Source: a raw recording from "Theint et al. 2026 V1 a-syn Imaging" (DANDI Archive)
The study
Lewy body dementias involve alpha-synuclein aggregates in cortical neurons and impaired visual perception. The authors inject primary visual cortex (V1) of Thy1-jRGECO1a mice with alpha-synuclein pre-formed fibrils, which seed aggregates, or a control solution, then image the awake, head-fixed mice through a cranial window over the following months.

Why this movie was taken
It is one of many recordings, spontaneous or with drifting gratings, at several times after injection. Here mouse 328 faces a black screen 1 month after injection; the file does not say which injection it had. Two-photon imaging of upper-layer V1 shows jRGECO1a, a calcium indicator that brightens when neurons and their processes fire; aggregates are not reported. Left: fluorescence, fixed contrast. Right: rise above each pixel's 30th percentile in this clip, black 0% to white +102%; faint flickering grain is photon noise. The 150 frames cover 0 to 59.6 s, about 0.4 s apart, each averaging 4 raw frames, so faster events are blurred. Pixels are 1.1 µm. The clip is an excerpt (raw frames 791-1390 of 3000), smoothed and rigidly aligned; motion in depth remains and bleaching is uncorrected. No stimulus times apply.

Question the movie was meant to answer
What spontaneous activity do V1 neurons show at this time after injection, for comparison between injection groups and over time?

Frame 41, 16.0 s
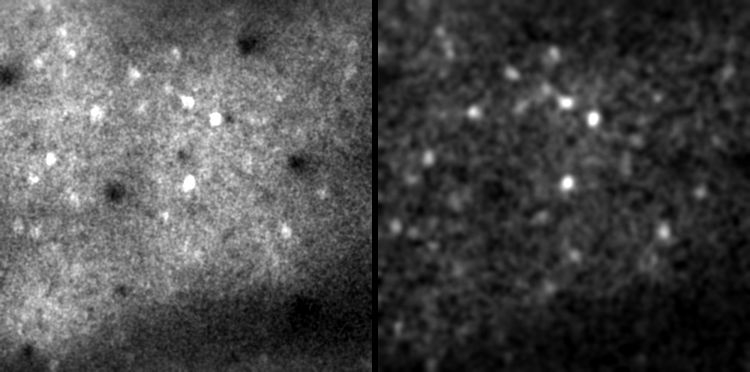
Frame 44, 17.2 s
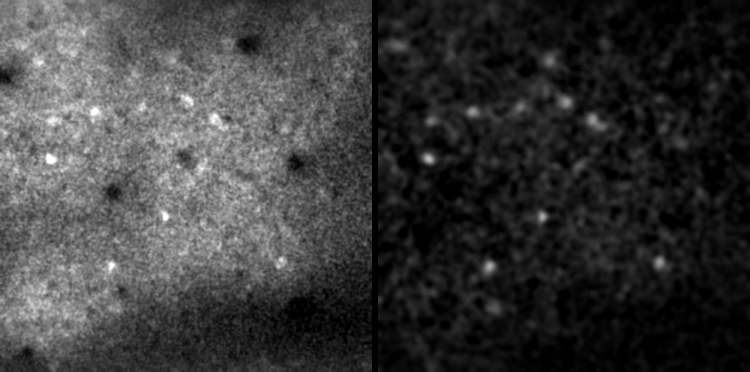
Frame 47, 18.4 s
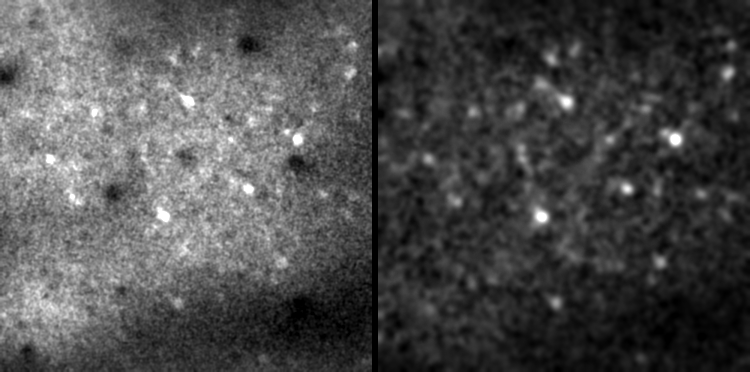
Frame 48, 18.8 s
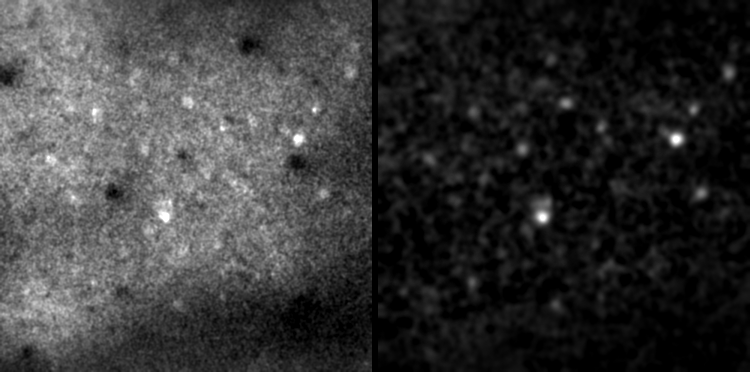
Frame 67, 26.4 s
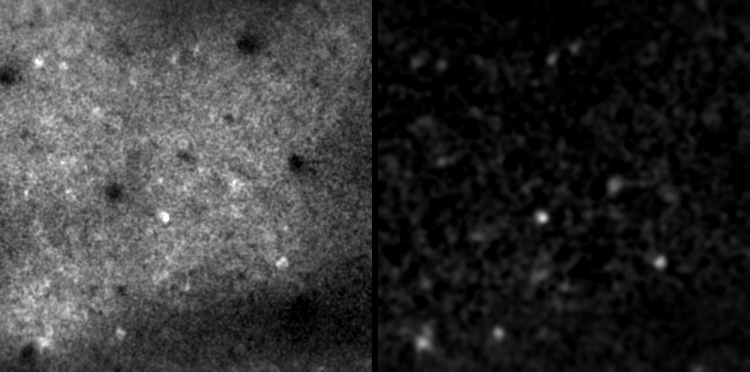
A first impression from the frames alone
The trio looks like part of a larger lattice: a straight row of four spots meeting a second bent row at the trio's apex. Seen: at 50.8 s four nearly evenly spaced spots lie on one straight diagonal. The middle two are the trio's apex and right member. The outer two sit at the same positions as spots lit at 16.0 s. At 35.6 and 48.4 s a second row runs from the trio's left member through the apex and continues upward. Straight bridges appear only in volleys. Inference: two dendrites may cross or branch at the apex, with bright spots where branches dive or thicken, or a few neurons may have aligned processes. The lower-right end spot also fires apart from the rest (16.8, 36.4 s). If the row is one arbor, that would mean compartment-specific calcium events; otherwise an independent soma lies on the line. The notes treat the trio as probable separate somata and do not describe the longer row.

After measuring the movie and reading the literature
Bright cells joined in a V, no lattice
In awake mouse visual cortex, three soma-sized spots are joined by two thin strands in an upside-down V during some bursts of activity, but the longer "lattice" of aligned spots around them is no more regular than chance and shows no strands, so this is most likely ordinary neighbouring neurons with slanting dendrites.

The test that would decide this, a z-stack or the 10 Hz raw data, cannot be run here. What follows concerns one V in one 60 s excerpt.

The first reader saw a trio of spots as part of a lattice: a straight row of four meeting a bent row at the trio's apex, joined by bridges, perhaps one arbor or two crossing dendrites.

The spots are real, soma-sized and evenly spaced at 33-35 µm. But the apex lies 3.9 µm off the row's line and the second row bends. When the 81 volley spots are jittered, an equally regular foursome appears in 45% of shuffles. The lattice needs no explanation beyond a crowded field.

The bridges split the claim. The strands from the apex to the left and right spots are present in 8 and 10 of 14 volley frames, against a 5% expectation from quiet frames, and beat all 17 other eligible pairs. They lean on frames 45, 46, 75 and 90: without these they only just exceed the best other pair. In a straight-line test the left strand was no better than unconnected pairs, because it bows. No strand to the outer spots was detected (0, 1 and 0 of 14 frames), but injected strands show that faint ones would be missed. The lower-right spot fires alone at frame 92 and the upper-left at 146.

Who owns the strands is untested. Each fits its outer spot best, marginally, and the left one fits the apex nearly as well. At frame 129 all three spots are active and no strand shows, which no ownership model explains. The trio's residual correlations (0.20-0.31) are matched by unconnected spots (up to 0.40), so they prove no link. Sibling branches of V1 layer 5 neurons correlate at about 0.92, and one time course does not fit the trio. I infer separate neurons with slanting dendrites, like the oblique layer 2 cells described in slices; a single branching arbor is not excluded.

Could processing have made the V? Smoothing gives under 1 unit of overlap. Averaging four frames and 0.4 s blur hide any order of firing. Depth motion coincides with the volleys: frames 45, 46 and 75 are among the 12 lowest in vessel correlation. But depth-shifted quiet frames show no strand, so motion alone is insufficient, though it may help bring strands into focus. The excerpt and choice by eye limit generality.

None of five other movies shows a V, but only 24 pairs were testable, two of them false hits. The source paper could not be opened; the record does not mention this. The injection group is unknown, so nothing here bears on alpha-synuclein. The finding is probably ordinary anatomy, made visible by activity.

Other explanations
1) B is a soma whose dendrites pass A and C (about 30%, counted inside the 75% above). For: AB partly follows B; B is the brightest of the three in z at frames 45, 46 and 75. Against: BC does not follow B (t 0.4); at frame 129 B is bright with no strand; C tapers towards B by eye.
2) A, B and C are one arbor branching at B (about 15%). For: V geometry; raw correlations 0.72-0.78; both strands in 7 of 14 volley frames. Against: A and C are soma-sized; single-time-course residual 1.74; frames 125 and 130 differ between members; V1 sibling tuft branches correlate at 0.92. Noise and blur lower our figures, so it is not excluded.
3) The whole row is one arbor, or two dendrites crossing at B, with compartment-specific events (about 4%). Against: chance-level alignment, no detected outer strands, E and D firing alone. For: faint outer strands could be missed.
4) Smoothing, averaging, selection or motion artefact (about 6%). Against: overlap predicts under 1 unit; lateral shift is 0.19 px in volley and quiet frames; 14 depth-shifted quiet frames show no strand (AB 1.6, BC -3.2). For: three of the four best strand frames (45, 46, 75) and also frame 129 are among the 12 lowest of 150 in vessel correlation, so depth motion coincides with the volleys; the claim was chosen by eye from many spots.

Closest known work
Nearest opened: PMC5742574 (opened in part). Layer 2 marginal neurons of mouse temporal cortex (36 cells) have "apical" dendrites tilted more than 45° from the pia, in either direction. Same: slanting proximal dendrites of upper-layer cells, which would appear in a horizontal plane as strands. Differs: slices, another cortical area, no calcium imaging, no convergence. Left as new: nothing established; only one in vivo example in V1 with unproven ownership.
PMC6974354 (opened in part): in awake mouse V1, apical tuft branches of one layer 5 neuron correlate at 0.92, about 3% of transients branch-specific. Same: calcium in V1 arbors. Differs: sparse labelling and known anatomy; it argues against the compartment reading.
PMC6181368 (opened in part): Thy1-jRGECO1a lines label layer 2/3 and layer 5 pyramidal cells, with layer 2/3 V1 cells imaged. Same indicator and region; no spot geometry in the passages read.
PMC8376248 (not opened): co-active ensembles in layer 2/3 of mouse visual cortex; related to the volleys, not the strands.
PMC7297530 (not opened): EM of apical dendrite innervation at the L1/L2 border; anatomy only.

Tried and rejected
Straight-line bridge test: weak, and AB no better than unconnected pairs, because the strands bow. Added after review: leave-one-out per-frame count, comparison without the trio in the null, random placements, dropping the four best frames, injected strands as a sensitivity control, and depth-shifted quiet frames. Lattice test by jittered positions: chance. Collinearity of A-B-F: not straight. Same field in other movies: no match. Two hits in rec_16235921: no strand by eye. Excess correlation as proof of connection: rejected, since unconnected spots show as much. Not possible: 10 Hz raw frames, unsmoothed data, all 3000 frames, z-stack.

